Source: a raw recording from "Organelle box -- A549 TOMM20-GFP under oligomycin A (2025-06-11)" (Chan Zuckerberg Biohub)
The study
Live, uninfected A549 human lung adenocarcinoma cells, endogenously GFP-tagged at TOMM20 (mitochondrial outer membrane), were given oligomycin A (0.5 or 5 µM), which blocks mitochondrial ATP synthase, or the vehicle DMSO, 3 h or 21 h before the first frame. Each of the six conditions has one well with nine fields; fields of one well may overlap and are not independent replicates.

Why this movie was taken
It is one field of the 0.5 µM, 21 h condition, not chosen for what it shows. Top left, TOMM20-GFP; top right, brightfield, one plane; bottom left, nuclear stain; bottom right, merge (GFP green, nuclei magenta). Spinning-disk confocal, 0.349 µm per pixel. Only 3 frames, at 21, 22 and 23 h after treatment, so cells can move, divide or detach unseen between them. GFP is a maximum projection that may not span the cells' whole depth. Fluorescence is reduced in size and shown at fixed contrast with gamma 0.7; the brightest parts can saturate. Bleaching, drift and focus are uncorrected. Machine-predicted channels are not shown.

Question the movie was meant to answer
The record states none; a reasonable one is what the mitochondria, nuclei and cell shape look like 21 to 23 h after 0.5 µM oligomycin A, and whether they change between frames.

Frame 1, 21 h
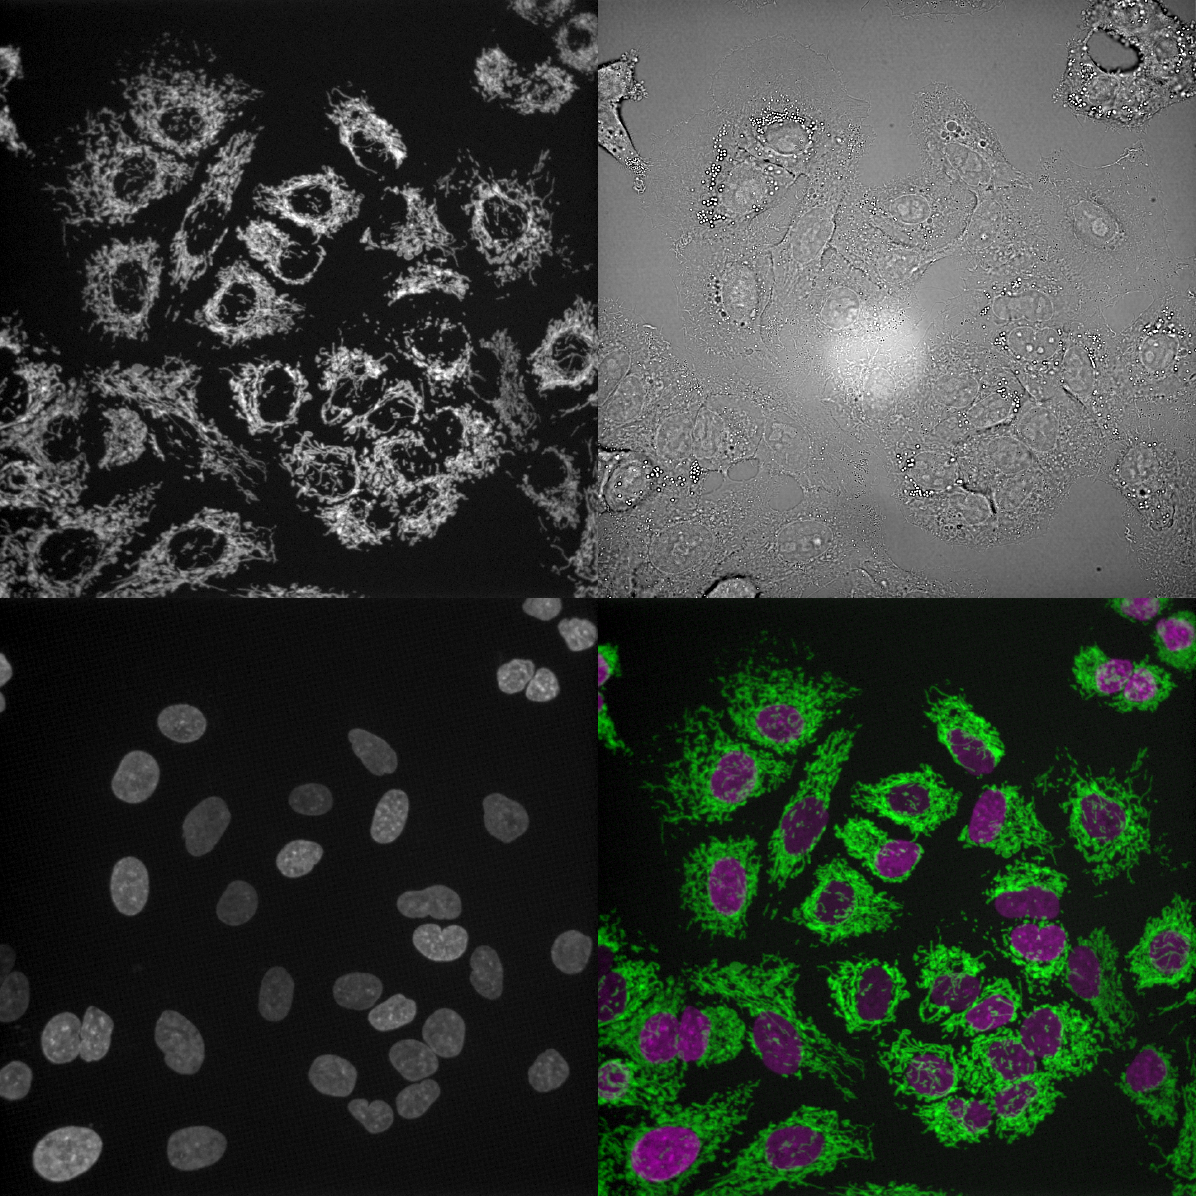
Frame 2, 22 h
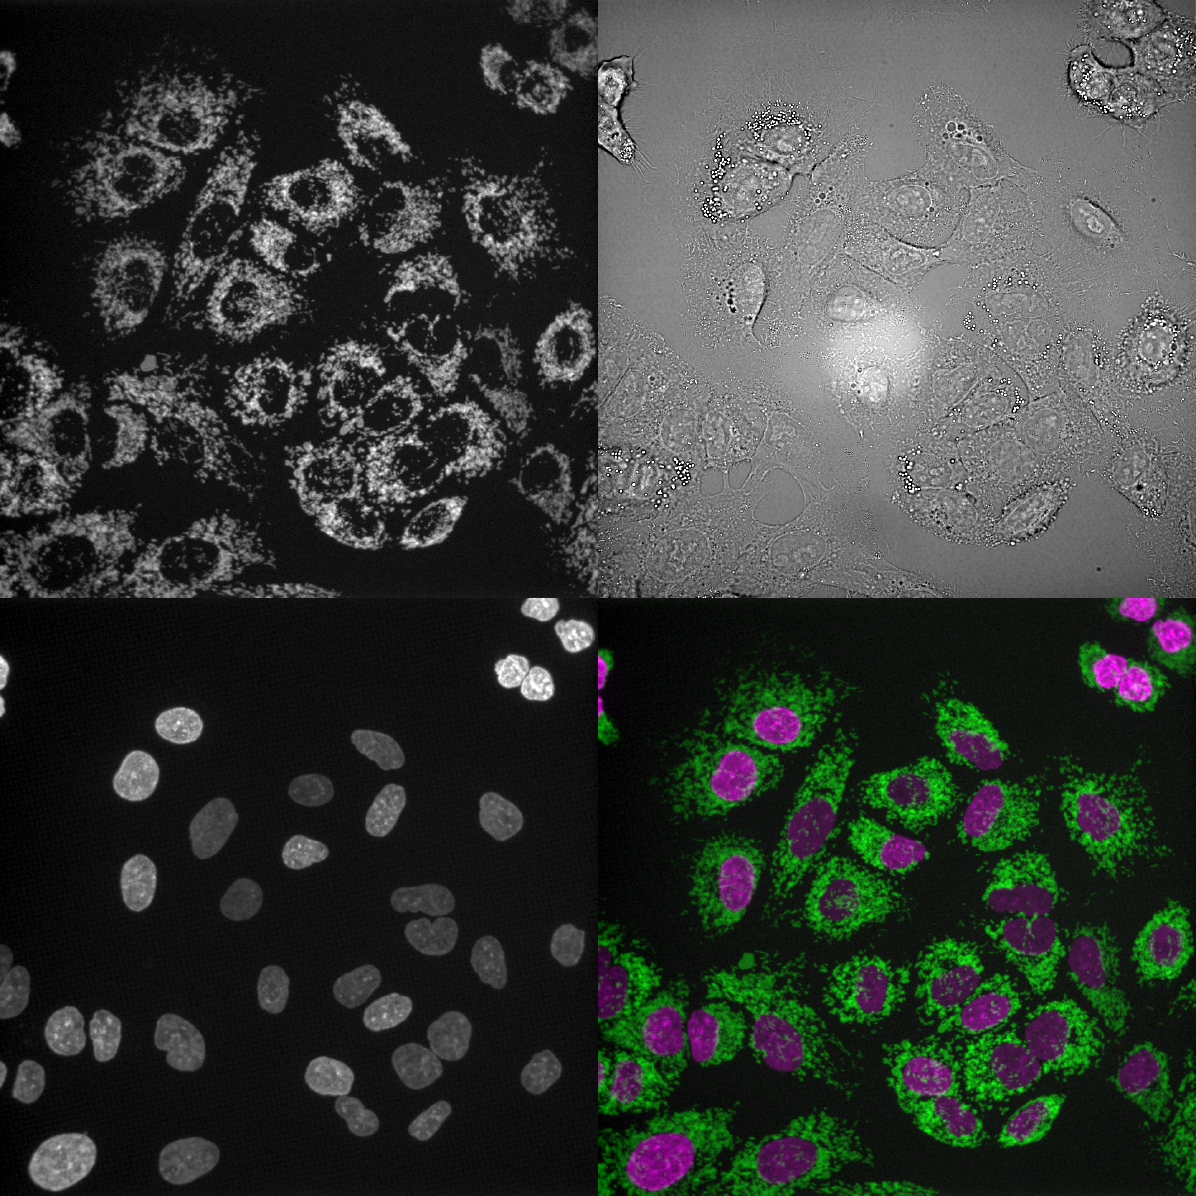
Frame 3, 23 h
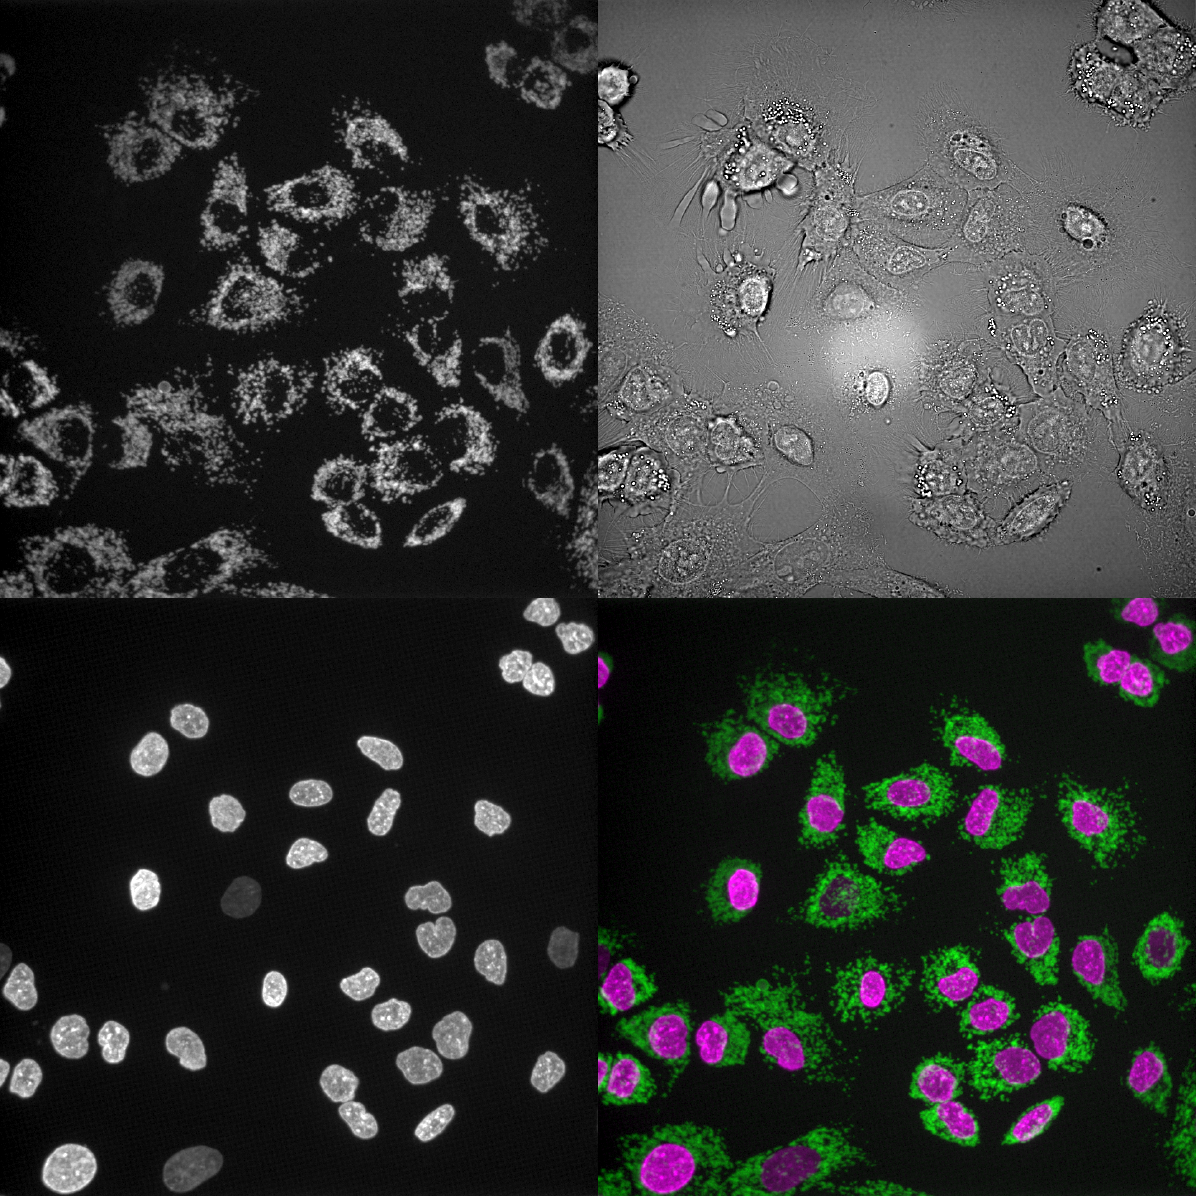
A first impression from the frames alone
Nuclear dye rises cell by cell, in early, late and non-responding classes, after mitochondria have already fragmented. Seen: a minority of nuclei brighten strongly by 22 h, most others only by 23 h, and three stay dim although their mitochondria are also punctate. Several late nuclei, such as that of the elongated cell, start among the dimmest and end bright. Inference: each cell may cross a threshold at its own time, with failure of dye export or membrane barrier rather than gradual staining. Shared fragmentation with unshared dye entry would separate two steps of the injury. A non-switch explanation is slow staining with cell-specific efflux; three hourly frames and possible saturation cannot exclude it.

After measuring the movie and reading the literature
DNA stain jumps in some cells, not others
In one field of oligomycin-treated human lung cancer cells, 23 of 27 tracked nuclei gained more than 1.5-fold DNA stain over two hours, at different times, while three did not change; the cause is untested, and mitochondria also shortened in the one untreated field examined.

What is missing comes first. Nothing here measures dye identity, transport, ATP or membrane integrity, and no well was imaged only once. The cause is therefore inferred.

What is seen is solid. In the main field 23 of 27 tracked nuclei gained more than 1.5-fold stain between 21 and 23 h: seven in the first hour, sixteen in the second. The three named holdouts stayed within 15%. Several of the dimmest nuclei ended bright. Nuclear area shrank alike in both groups, background was steady and saturation slight. The nuclear projection is undocumented, so I measure brightness times area, not whole-nucleus dye; projection could shift values, but hardly make two- to fourfold jumps beside unchanged neighbours.

The classes are softer than named. Only three of seven early cells plateau, and 12 of 16 late cells are quiet and then jump. Two groups of fold change are clear in only two of six fields.

Rising cells sit beside flat ones in all five other movies, including DMSO (4 of 18). One same-well oligomycin field (9 of 29) does not differ from DMSO. A drug effect is suggested, not shown.

The mitochondrial sequence fares worse. After 21 h in 0.5 uM oligomycin, networks are still present in frame 1. They shorten by frame 2, as in the 3 h well and, less strongly, in DMSO. Dimming does not explain this in five fields; blur could match the number in DMSO, though separate short mitochondria are visible. Imaging or handling is thus the likelier trigger. Holdouts shorten like responders, so shortening is not enough for dye rise, on three or four cells in this field.

What makes dye jump? Late responders keep their unequal dye for an hour, then become alike: spread 0.57, 0.57, 0.24 in main. The same holds in the three other 21 h oligomycin fields, 53 cells in all, and the gain falls with frame-1 dye. A common ceiling is expected if uneven export fails. Oligomycin restores Hoechst accumulation in ABCG2-expressing cells, and A549 contains dye-excluding, ABCG2-rich cells.

Against this, cells in the 3 h field and DMSO do not converge, population spread widens in five of six fields, and brighter cells gain more in one. Any uptake to saturation would also converge. Brightening accompanies cell retraction in four of six fields, so early death is a serious rival.

I hold export loss at about one half. PMC8121950 already supplies the biology in bulk; staggered single-cell timing and convergence are what I did not find in print. An ABCG2 inhibitor, an impermeant dye and minute-scale imaging would decide it.

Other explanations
1. Dying or retracting cells take up or bind more dye (leakier membrane, more accessible chromatin), about 30%. For: retraction and blebbing in frame 3; dye gain correlates with brightfield contrast gain in 4 of 6 fields (rho 0.46, 0.44, 0.57, 0.77); in other4 and other7 dye gain goes with GFP loss (rho -0.41, -0.50). Against: no brightfield link in 5 uM or DMSO, no GFP link in main (-0.02). Untested: impermeant dye. Uptake to saturation could also give convergence.
2. Slow continued staining with cell-specific efflux and no switch, about 15%. For: 11 of 29 nuclei in other4 and 8 of 18 in DMSO rise 1.2-1.5x; early cells keep rising; bimodality weak in 4 of 6 fields. Against: 12 of 16 late main cells are quiet for an hour and then jump.
3. Compaction, focus, cell height, projection or saturation, about 5%. Equal area loss, stable background and low saturation argue against. The nuclear panel's projection is not documented; a maximum or single plane measures brightness, not whole-nucleus dye, so 'total' here is area times median. Such effects could add tens of percent, not 2-4x beside unchanged neighbours.
4. Local dye or light: neighbours resemble each other in some fields (early gains p 0.001 main, 0.013 other2; two-hour gains 0.001 other7, 0.03 5 uM), not in other4 or DMSO.

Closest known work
Nearest: PMC8121950 (opened, passages). Oligomycin or rotenone restores Hoechst accumulation in HEK293T-ABCG2, and doxorubicin in resistant cells. Same: oligomycin and a Hoechst-type dye. Differs: population flow cytometry, pump overexpression. Left as new: staggered timing per cell, holdouts, and convergence of late cells, in A549.
PMC3206937 (opened, passages): 3-bromopyruvate ATP depletion abolishes Hoechst exclusion; other drug, no timing.
PMC2234429 (opened, passages): A549 side population, ABCG2 raised 2.5-fold; no oligomycin.
PMC6123973 (opened, passages): live Hoechst saturates at a DNA-content level and efflux blurs it; no injury.
PMC3599614 (opened, passages): Hoechst time-lapse in apoptotic neurons; no stepwise rise in the passages read.
PMC11468280 (opened, passages): warns of Hoechst toxicity and of phototoxicity at high magnification.
PMC11853634 (opened, passages): light alone alters mitochondrial shape, with red dyes in fibroblasts.
PMC8406135 (abstract only): bimodal efflux-dependent response to protonophores in bacteria.

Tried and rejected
Compaction, saturation and background as sole cause: rejected. Convergence as frame-1 noise or clipping: re-tested from frame 2 and without saturated nuclei, it holds in four fields. Mitochondrial length against dye gain: no significant link in any field. Shortening as a dimming artefact: rejected for five fields, but in 5 uM dimming explains much of the change (32.1 to 26.8 measured, 28.1 dimmed); blur cannot be excluded by the measure. Close nuclear pairs are more alike than random pairs in the five oligomycin-treated fields checked where pairs sufficed (4 of 4), not in DMSO; only 4-6 pairs each. DMSO 3 h and 5 uM 3 h were not opened (five-movie limit).

